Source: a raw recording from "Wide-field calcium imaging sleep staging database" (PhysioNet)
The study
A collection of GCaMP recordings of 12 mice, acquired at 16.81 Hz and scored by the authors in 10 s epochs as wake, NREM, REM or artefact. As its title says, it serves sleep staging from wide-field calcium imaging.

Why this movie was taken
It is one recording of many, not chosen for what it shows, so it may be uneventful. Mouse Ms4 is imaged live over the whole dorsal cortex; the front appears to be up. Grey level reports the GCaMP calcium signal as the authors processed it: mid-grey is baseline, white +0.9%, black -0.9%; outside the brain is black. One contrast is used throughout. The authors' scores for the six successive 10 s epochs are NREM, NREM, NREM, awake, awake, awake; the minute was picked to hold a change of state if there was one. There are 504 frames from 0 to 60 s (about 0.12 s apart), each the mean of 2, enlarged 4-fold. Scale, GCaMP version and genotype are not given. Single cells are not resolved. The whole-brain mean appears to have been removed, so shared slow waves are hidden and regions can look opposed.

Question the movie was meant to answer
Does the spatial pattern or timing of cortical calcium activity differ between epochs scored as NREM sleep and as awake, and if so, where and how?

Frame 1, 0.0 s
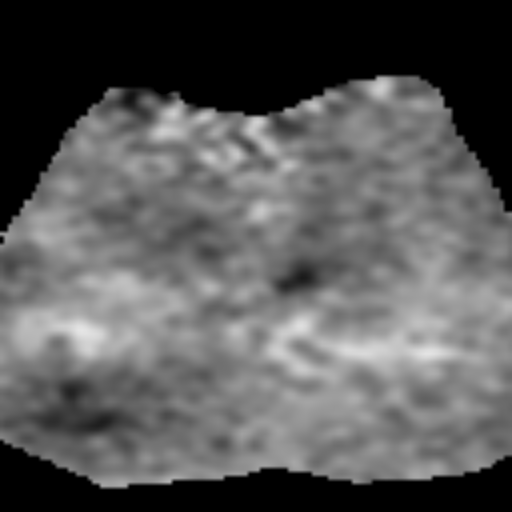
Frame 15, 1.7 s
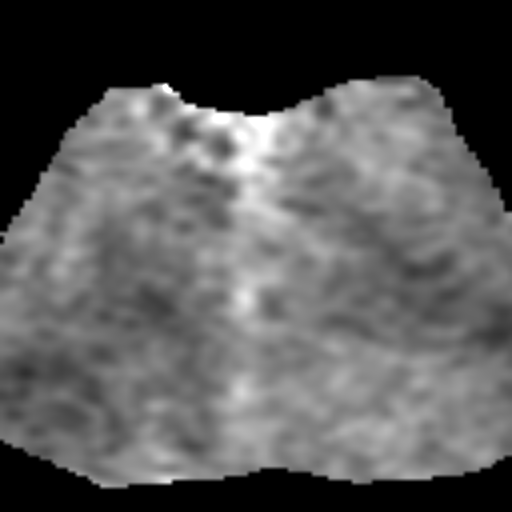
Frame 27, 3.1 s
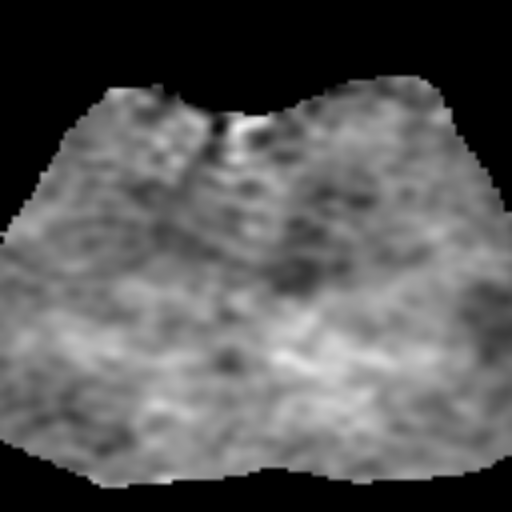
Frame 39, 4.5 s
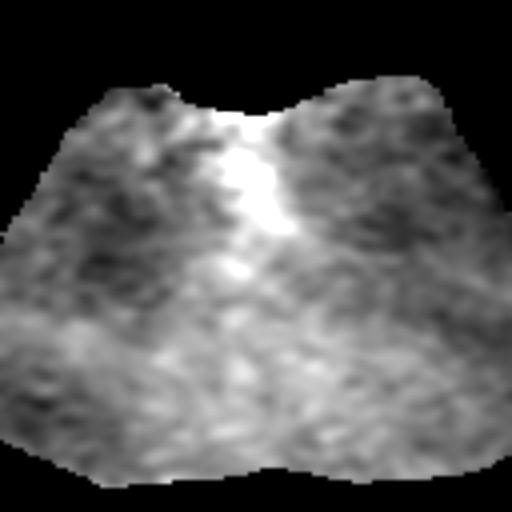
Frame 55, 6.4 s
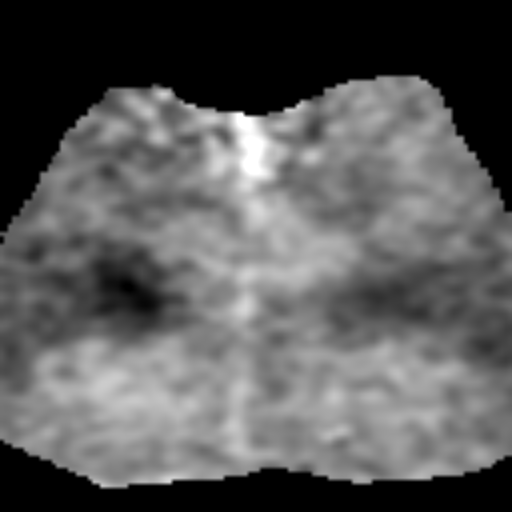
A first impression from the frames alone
Front-back balance may recur about every 8 s, with a phase shift just before the scored awakening. Seen: under awake scores the posterior or parietal band peaks near 35.5, 43.5 and 51.1 s, with a slight posterior rise at the end. Frontolateral rises fall between them, near 30.9, 37.5-38.7, 45.8-46.2 and 54 s. Midline strips appear near 1.7, 9.5, 17.1 and 25.6 s, then 29.3, 37.3, 45.3 and 52.2 s. Both series are spaced roughly 7 to 8.5 s, but they are offset by about half a cycle. The offset falls where the posterior band doubles (24.3 and 27.9 s) before the first awake epoch. Known: vasomotion in rodent cortex is near 0.1 Hz and can leak into GCaMP signals. Inference: a slow vascular or arousal rhythm could gate the frontal-posterior alternation and be reset near waking. The notes treated these events singly. The times were picked by eye, and other bright midline periods (4.5-6.4 s, 19.6-22.4 s, 52.8 s onward) and the long frontal bias at 10-23 s do not fit cleanly.

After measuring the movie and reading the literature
Four-second rhythm, not eight; no reset at waking
In this one-minute recording of one mouse, the front-back alternation over the cortex repeats about every four seconds rather than eight and shows no half-cycle shift at the scored awakening; its fixed streaky pattern suggests leftover blood-flow signal, but that cause is untested.

The tests that would settle the biology cannot be run: there is no haemoglobin channel, vessel image, movement trace or full-length recording here, and only one transition was tested for the claimed reset.

What is seen. Posterior cortex, frontolateral cortex and midline do brighten in turn, and most of the reader's times are right. But in three of four whole-minute traces the dominant rhythm is 0.267 Hz, about 3.8 s, beyond surrogates; the frontal trace alone misses significance. The same three traces keep it in both 30 s halves. None of five traces, whole or halved, has a peak near 8 s, although an injected 8 s rhythm with a half-cycle reset is detected at one standard deviation. Weaker 8 s rhythms remain possible. In wake, frontal and posterior events do tend to be large on alternate 4 s cycles, which is what the reader noticed, but that rests on four cycles.

The phase shift. Half of an 8 s cycle is one whole 4 s cycle, so the apparent shift requires no change. Phase near 0.26 Hz changes by at most 0.08 cycle at the awakening in nine of nine overlapping traces, while a deliberate 2 s cut is detected. Because about a fifth of surrogates also show tiny jumps, I exclude a half-cycle reset but do not claim an uninterrupted clock. Fitting the reader's list to 3.92 s looked persuasive, but random lists of similar spacing fit as well, so I withdraw it.

What carries it is untested. The rhythm's map is streaked and branching, stable across halves (r=0.85), like slower fluctuations and unlike 1-3 Hz activity. I favour residual blood signal, about 0.6. Against: the map is missing in Ms4_fc1, left-right asymmetry weakens after alignment, the bands are bilaterally correlated at 0.97, and amplitude does not rise in NREM.

Processing. The whole-brain mean appears to have been removed, which can produce front-back opposition but not a period. The one-minute excerpt leaves few cycles and favours picking patterns by eye.

Replication. The 8 s peak appears in 0 of 5 other movies. A 0.20-0.283 Hz peak appears in 2 of 5, both from Ms4 and at different frequencies; 0 of 2 other mice over the full range. Phase continuity did not replicate.

Literature. The record reports no rhythm; its paper was not found. The nearest opened work (PMC5648115) shows GCaMP and haemoglobin agreeing at 0.08-0.4 Hz. What is left as new is small.

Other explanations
1) True 8 s rhythm reset before waking (as proposed). For: wake events large on alternate cycles; autocorrelation p=0.002-0.07. Against: no peak in 5 of 5 traces or in either half although the injected version is found at 1 SD; 0 of 5 movies. About 0.05.
2) Neural bilateral front-parietal alternation near 0.26 Hz, perhaps with a vascular echo. For: bilateral r=0.97, GCaMP signal, Culver-type pipelines correct haemoglobin. Against: streaked fine map, similarity to slower bands only. About 0.25.
3) Body or brain motion against vessel edges. For: strongest at anterior rim and midline. Against: broad posterior band, present in NREM. No movement trace; about 0.1.
4) Heartbeat aliased by pair-averaging to 8.4 Hz. Inference only: strongly attenuated and would need a very steady heart rate. About 0.03.
5) Processing: whole-brain-mean removal can make regions look opposed. It can create the opposition but not the period. The remaining mean also peaks at 0.22-0.31 Hz (p=0.002), so a shared 0.26 Hz signal is plausible.
Rivals 2-4 concern the carrier, so they add to the 0.6 above; 1 and 5 concern the claim.

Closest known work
Nearest opened: PMC5648115 (passages): transcranial GCaMP6 with haemodynamics at 16.8 Hz. Same: imaging rate, and a 0.08-0.4 Hz band where GCaMP and HbO2 connectivity agree; ratiometric haemoglobin correction. Differs: awake/anaesthetised, no natural sleep; the passages read give no 0.26 Hz peak.
PMC7758068 (passages): blood volume and arteriole diameter in mouse NREM, REM and wake. Same: low-frequency haemodynamics across states. Differs: 0.1 Hz, much stronger in NREM, which fc2 is not.
PMC11023696 (passages): spontaneous cortical vasomotion near 0.1 Hz, entrained brain-wide at 0.25 Hz by visual stimuli. Same: vessels can follow 0.25 Hz. Differs: stimulus-driven; no 0.25 Hz peak before training.
PMC12285523 (passages): 0.06-0.2 Hz vascular oscillations, anaesthetised mice.
Not opened: PMC4188025 (abstract opening; conscious-mouse ear arterioles) and PMC9653484 (abstract opening; cortex-wide sleep-stage calcium patterns).
Left as new: at most one mouse's spontaneous 0.26 Hz front-back pattern, of unknown carrier.

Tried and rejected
0.1-0.15 Hz peak: none in 18 traces, 6 movies, nor in halves. Half-cycle jump at waking: none; 2 s cuts detected, 1 s cuts under-read in two of three traces, 3 s cuts wrapped. Comb fit of the reader's list: dropped as evidence because 66% of random lists do as well. Hemispheric asymmetry: weakened after allowing shifts. fc1 misregistration: not rescued by shifts up to 6 pixels. Neighbouring duplicate frames and saturation excluded. Phase slip near 53.5 s: amplitude collapses there, not interpreted. Not run: full-length recording, haemoglobin channel, movement trace, many transitions.

